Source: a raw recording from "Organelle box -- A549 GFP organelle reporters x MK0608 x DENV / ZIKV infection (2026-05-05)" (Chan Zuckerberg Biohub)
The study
Live A549 human lung adenocarcinoma cells, each well carrying one GFP organelle marker and one mCherry virus reporter, are imaged in 3D every 6 h on a spinning-disk confocal. Wells combine the antiviral MK-0608 (an inhibitor of viral genome replication) or its solvent DMSO with no infection or infection by dengue or Zika virus.

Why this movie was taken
It is one field of well E3, uninfected and given 30 µM MK-0608; with this marker, uninfected DMSO and Zika-infected DMSO wells were also filmed. Top left: GFP-SEC61B (endoplasmic reticulum), a maximum projection that may not span the cells' whole depth. Top right: label-free phase, one plane. Bottom left: mCherry pAL17, a Zika translocation sensor; from general knowledge, not the record, such sensors sit in the endoplasmic reticulum and move into the nucleus when cut by the viral protease. Bottom right: merge, GFP green, mCherry magenta. 0.353 µm per pixel. Only 4 frames, at 0, 6, 12 and 18 h after the first, so cells can move, divide or detach unseen. Gamma 0.7, fixed contrast; the brightest parts can saturate. No correction for bleaching, drift or focus. Fields of one well may overlap and are not independent replicates.

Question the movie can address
In uninfected cells given the drug, what do the endoplasmic reticulum marker, the sensor and the cells look like over 18 h, and does anything change?

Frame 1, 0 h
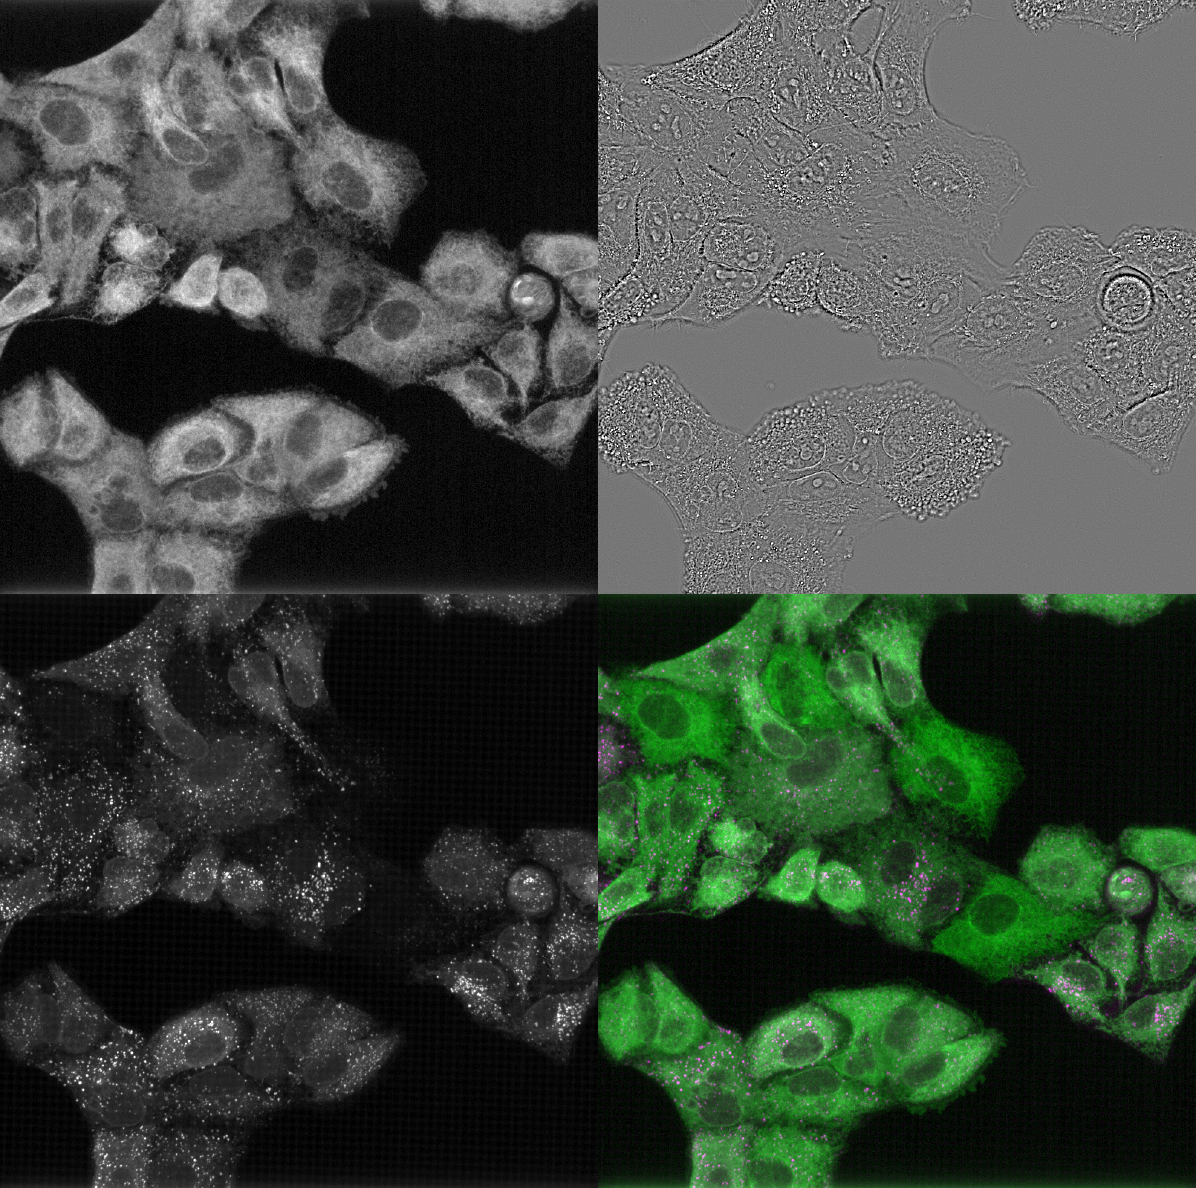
These A549 cells are lung epithelial cells growing as cohesive islands with free edges, and each carries a continuous endoplasmic reticulum (ER) that makes membrane and secretory proteins. SEC61B, part of the ER's protein-translocation channel, labels that network: it fills the cytoplasm, is finely meshed at thin margins and outlines the nuclei as the nuclear envelope, leaving their interiors darker. Zika remodels this membrane to replicate and cuts its polyprotein there, so a sensor tethered to the ER should release mCherry into the nucleus only when viral protease is present. MK-0608, a nucleoside analogue, targets the viral polymerase; with no virus here, the well tests whether the drug disturbs the cells and whether the sensor stays quiet.

At this first time point the sensor looks uncut, with a weak ER-like haze, no strong nuclear filling and many cytoplasmic puncta. The puncta lack matching SEC61B spots, so they are probably lysosomes holding acid-resistant mCherry, or aggregates. Several well-spread SEC61B-positive cells have almost no sensor, so expression is uneven and those cells could not report cleavage. Most cells are spread, with clear nucleoli in phase. One cell in the right-hand cluster has rounded up, perhaps for mitosis, though a dying cell could look similar. Beside it, a cell cut by the field edge has SEC61B lines fanning out between what look like nuclear lobes, with a sensor-bright centre, and a cell on the left also has a lobed nucleus beside dense ER. Some nuclear abnormality therefore predates this movie.

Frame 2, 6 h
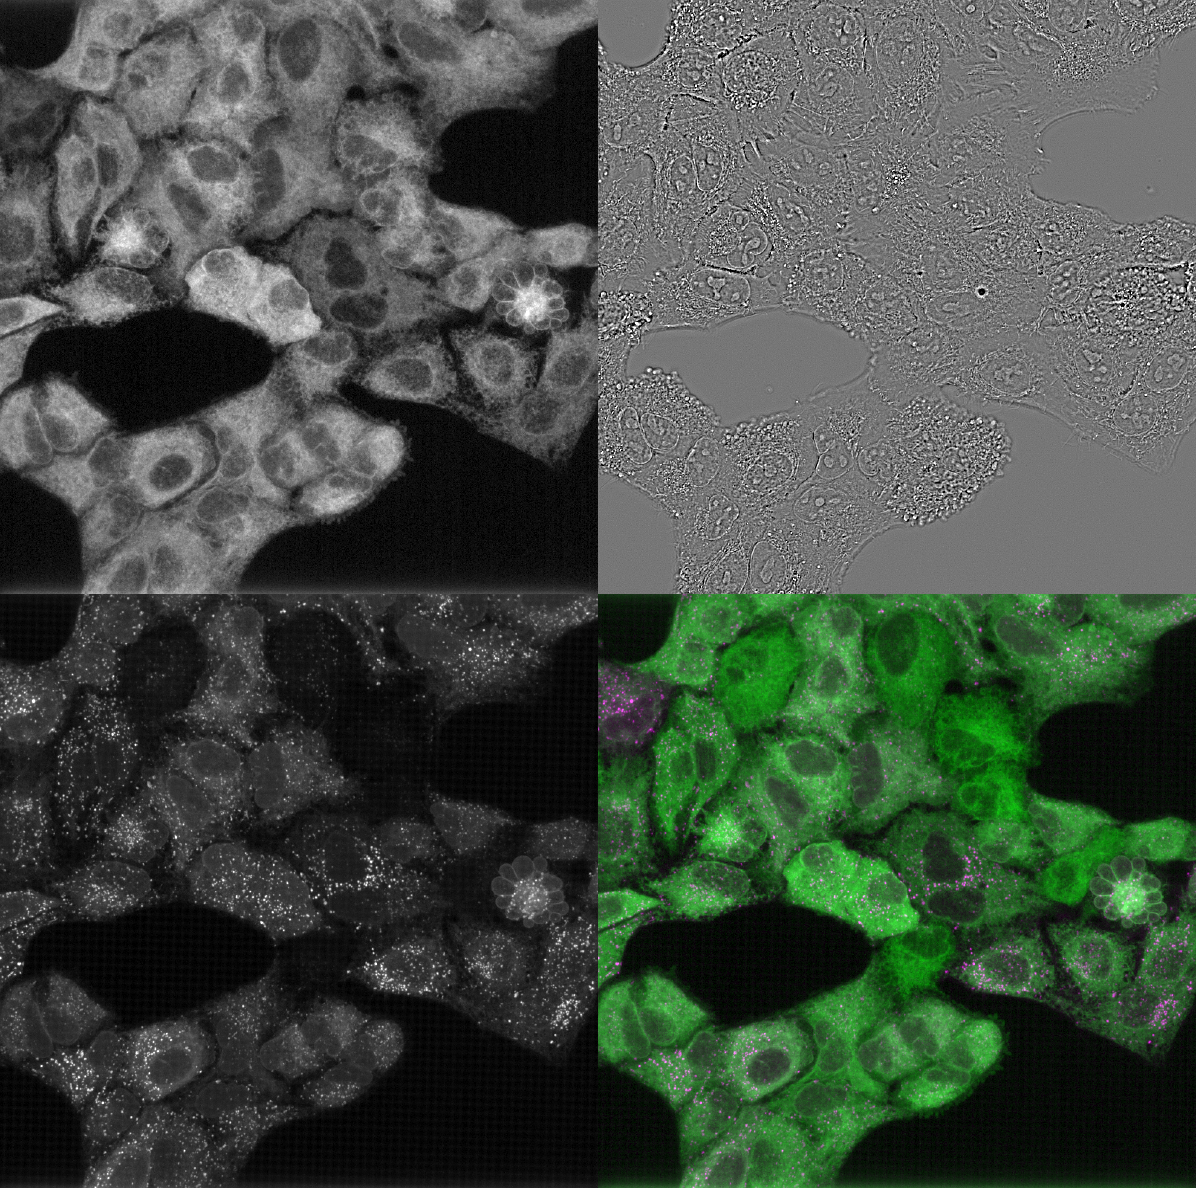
The A549 sheet is expanding and moving. Cells have advanced into the upper cell-free area and bridged to the lower island, enclosing much of the gap between them; the bare share of the field falls from about 40% to 27%. Two compact, SEC61B-bright neighbours at that gap have probably spread into the broader, two-nucleus pair now there, with a waist between them, as daughters do after division.

Near where the rounded cell sat, a cell now carries a rosette of small nuclear lobes or micronuclei, each rimmed by SEC61B, around a dense ER centre. It is probably the lobed, sensor-bright cell that the field edge cut at 0 h, shifted about 20 µm inward, because its old place is now empty. The rounded cell itself is a second candidate: leaving mitosis without dividing, and rebuilding envelope around scattered chromosomes, could also give this pattern. A milder, lobed cell on the left was already present at 0 h. Uninfected DMSO cells also show lobed nuclei around dense ER, so the form does not need MK-0608.

Elsewhere the ER stays finely meshed. The sensor remains uneven and punctate. Its faint nuclear signal stays mostly at or below that of the nearby cytoplasm, as in uninfected DMSO cells, which fits the absence of viral protease; projected ER may account for only part of it.

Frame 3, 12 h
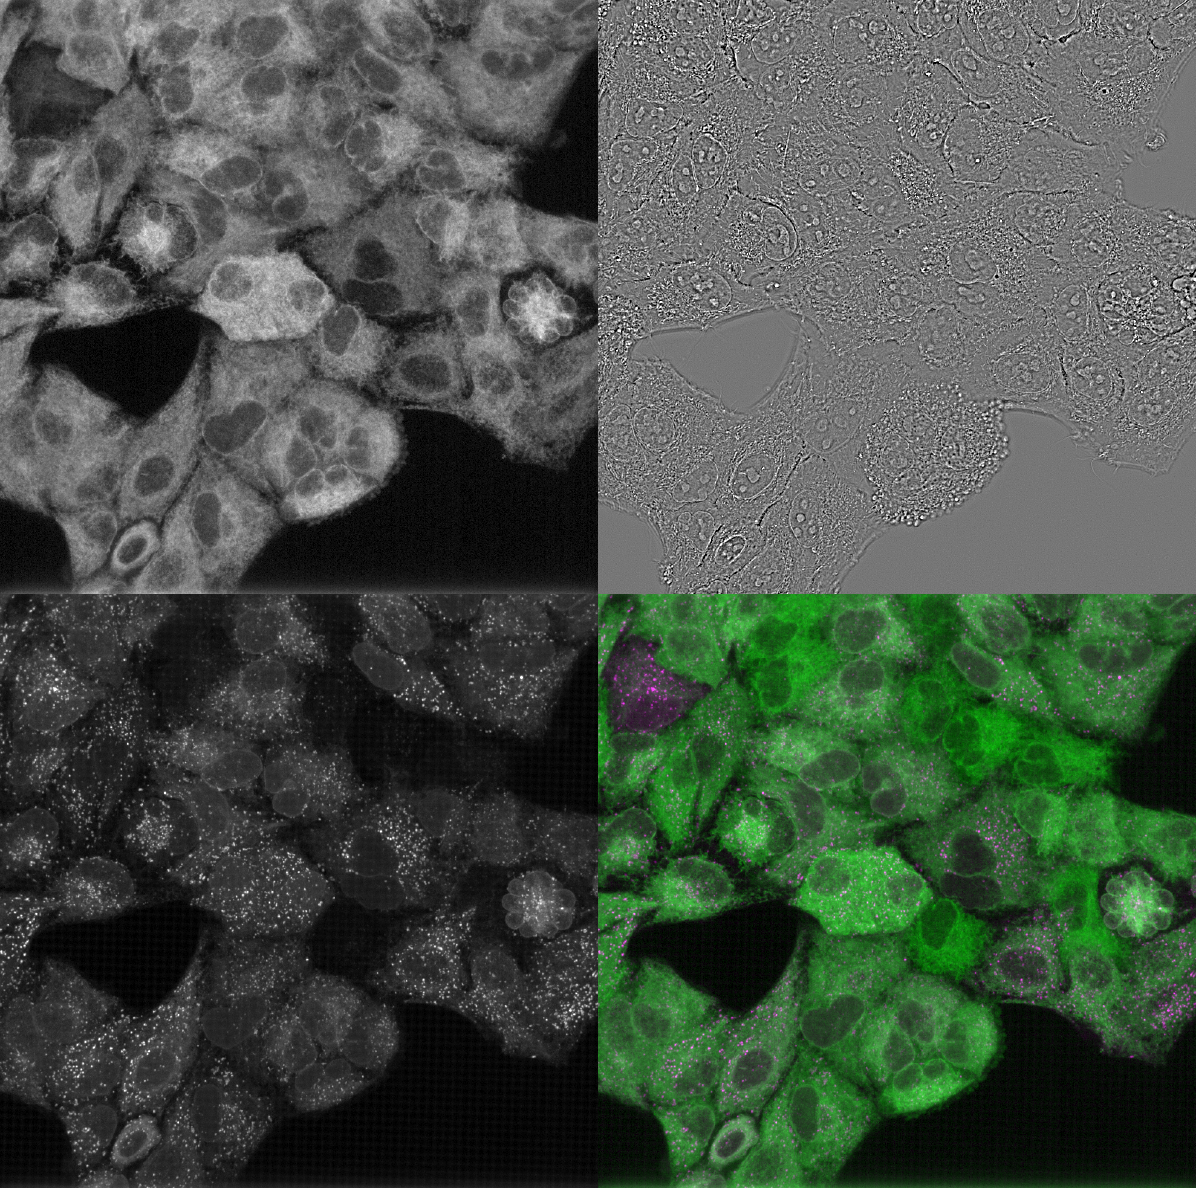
The sheet keeps closing: lower-island cells have spread up the side of the enclosed gap, narrowing it to a triangle of roughly 1,400 µm², from about 2,300 µm², while upper cells push further into the open area. Uninfected cells under MK-0608 can therefore still migrate and spread.

The lobed nucleus on the right persists around its ER-dense centre, as does the smaller version on the left. Both SEC61B and the sensor outline the right-hand cell's lobes, consistent with intact nuclear envelope and an uncut, membrane-held sensor. That suggests a lasting nuclear abnormality rather than a passing stage of division. The SEC61B-bright two-nucleus pair shows no clear border at this time. Two separate cells stood there at 0 h, so closely joined or overlapping neighbours are as likely as one binucleate cell.

A compact oval cell with a bright rim in both markers has appeared in the lower island. It still holds an oval nucleus with distinct nucleoli in phase, so it is not in mid-mitosis; its bright rim is ER packed around that nucleus, and it may be poorly spread, squeezed or engulfed by a neighbour. Elsewhere ER organization looks unchanged, and the sensor remains punctate without strong nuclear filling.

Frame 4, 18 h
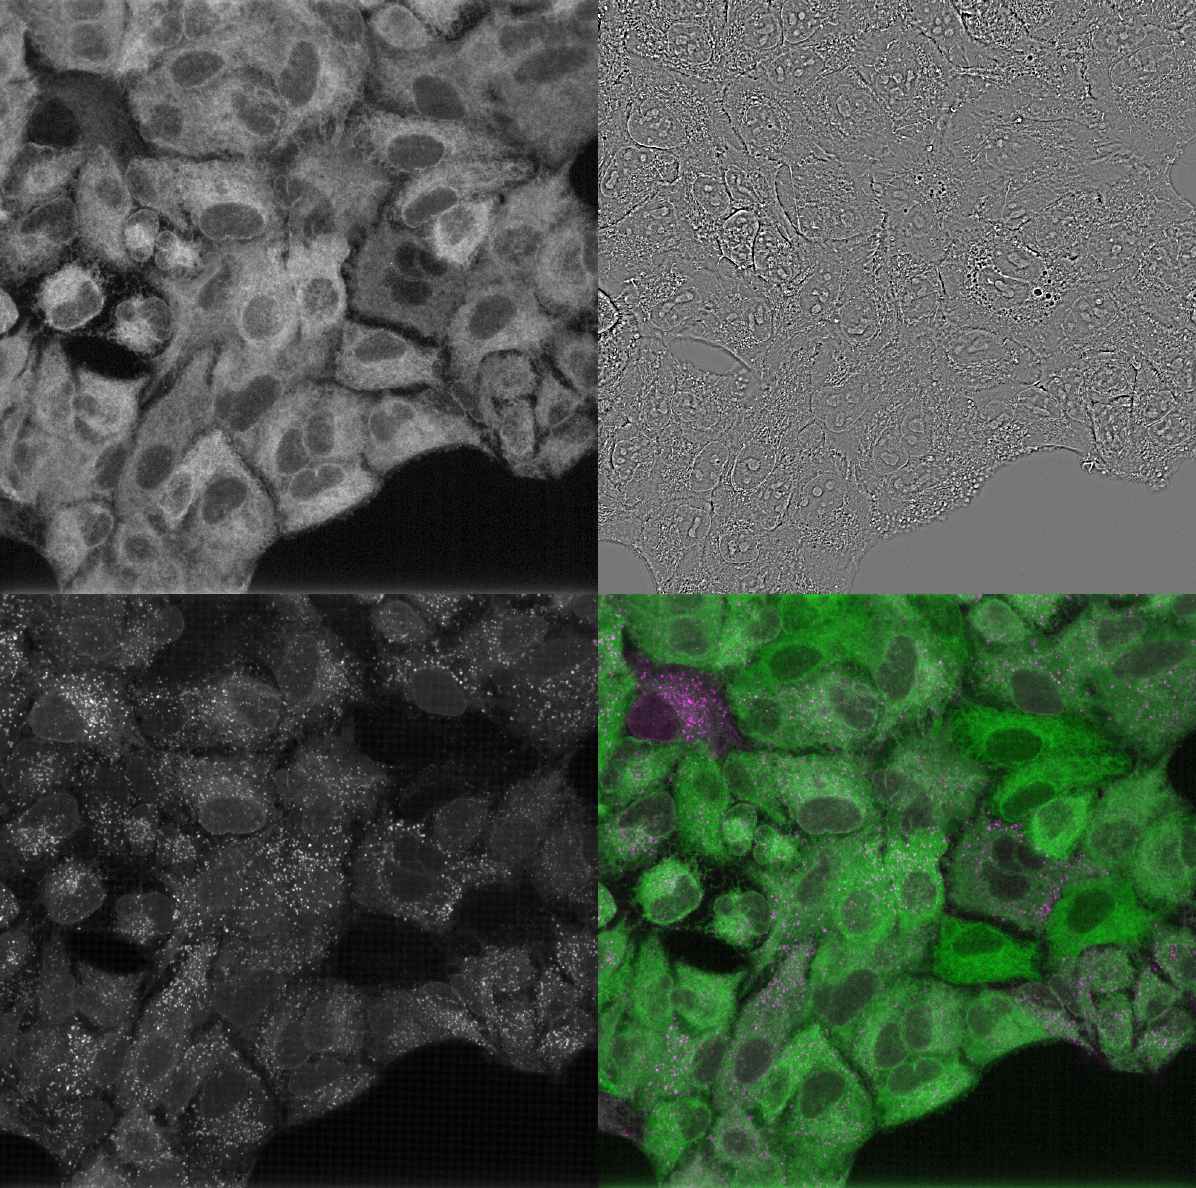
The uninfected A549 sheet goes on filling its free space under MK-0608. The enclosed gap has shrunk to a sliver of about 250 µm², the upper open area is almost covered, and cells at the lower margin have spread to smooth its notch. The SEC61B-bright pair has spread and dimmed; a seam in SEC61B and a ridge in phase now run between the two nuclei, favouring two neighbouring cells. Where the compact oval cell lay, a spread, sensor-rich cell now sits, so that cell may have flattened again rather than died.

The rosette cell is no longer recognizable where it was. It may have moved out of view, detached or changed shape, so its fate is unknown. By the gap, cells with ER drawn in beside the nucleus are still present; phase shows flat cytoplasm covering the ER-poor zones around them, so the ER is compact although the glass is not bare. Two small adjacent ones sit where the left-hand lobed cell was and could be its daughters from an unseen division. A cell with a lobed nucleus and weak SEC61B now has prominent perinuclear droplets in phase, perhaps vacuoles or lipid, which may indicate stress.

Most cells keep a finely meshed ER, and the sensor stays punctate and uneven without clear nuclear accumulation. Eighteen hours thus show no evident ER collapse or sensor activation. Lobed nuclei around dense ER also occur in uninfected DMSO cells, so nothing here ties them to MK-0608.

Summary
A549 cells carry a continuous ER where SEC61B channels handle new membrane and secretory proteins. The sensor should stay tethered to that membrane until Zika protease cuts it. Through 18 h under MK-0608, most cells kept a finely meshed ER and intact-looking nuclear envelopes, and the sensor stayed as a weak haze plus puncta. The puncta are probably lysosomal or aggregated sensor.

The main change was tissue-scale. Separate islands at 0 h bridged by 6 h, enclosing a gap that narrowed to a triangle at 12 h and a sliver at 18 h, while upper cells filled most of the open area. Bare area fell from about 40% of the field to 27, 19 and 12%. Spreading and migration clearly contributed; growth may have, but no division was caught. A cell with a rosette of nuclear lobes stood near the site of a 0 h rounded cell at 6 and 12 h and was no longer recognizable at 18 h. A similar lobed cell was already cut by the field edge at 0 h, so the rosette probably existed before. A low-SEC61B cell with two or more nuclei was traceable throughout and had droplets around its nuclei at 18 h.

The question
Largely answered. All four frames show a largely unchanged ER network and no clear nuclear accumulation of sensor: in the measured nuclei its diffuse signal was typically half to four-fifths of that in nearby cytoplasm, much as in uninfected DMSO cells. The sensor can respond, because in Zika-infected DMSO fields many nuclei filled with it between 6 and 18 h. The cells changed by spreading into free space, fastest between 0 and 6 h and more slowly after; DMSO fields closed too. Some nuclei were lobed or multiple, and cells with dense ER beside the nucleus persisted, but both were present at 0 h and both occur in uninfected DMSO fields. They therefore need no drug effect, although a few fields cannot exclude a change in frequency. Projection, uneven expression and 6 h gaps could hide subtle or brief changes.

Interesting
1. The rosette cell arranged SEC61B-rimmed nuclear lobes around dense ER (6 and 12 h, and probably at the field edge at 0 h). It could reflect an earlier exit from mitosis without chromosome segregation, perhaps from a monopolar spindle; in other cells with a weakened spindle checkpoint, blocking the spindle motor Eg5 gives polyploidy by failed cytokinesis (PMC4506520). The shape is clear; the origin is a guess. Filming DNA and centrosomes every few minutes, with and without drug, would test it.

2. Some cells near the closing gap have ER drawn in beside the nucleus with a ragged outer edge (0 to 18 h). Phase shows flat cytoplasm over the ER-poor zones, so the ragged edge belongs to the ER network and need not mean that the cell has retracted. They may be stressed, recently divided or simply a variant, since DMSO cells do the same. I am confident of the form, not the cause or any increase. A plasma-membrane marker with division and death markers, in both drug and DMSO wells, would separate these.

3. Sensor and SEC61B levels vary independently: some cells are SEC61B-bright and nearly sensor-free, while an upper-left cell at 6 to 18 h is the reverse. This is probably uneven transgene expression, fairly sure. Sorting or cloning double-positive cells, then infecting them, would show how many negatives are merely non-reporting cells.

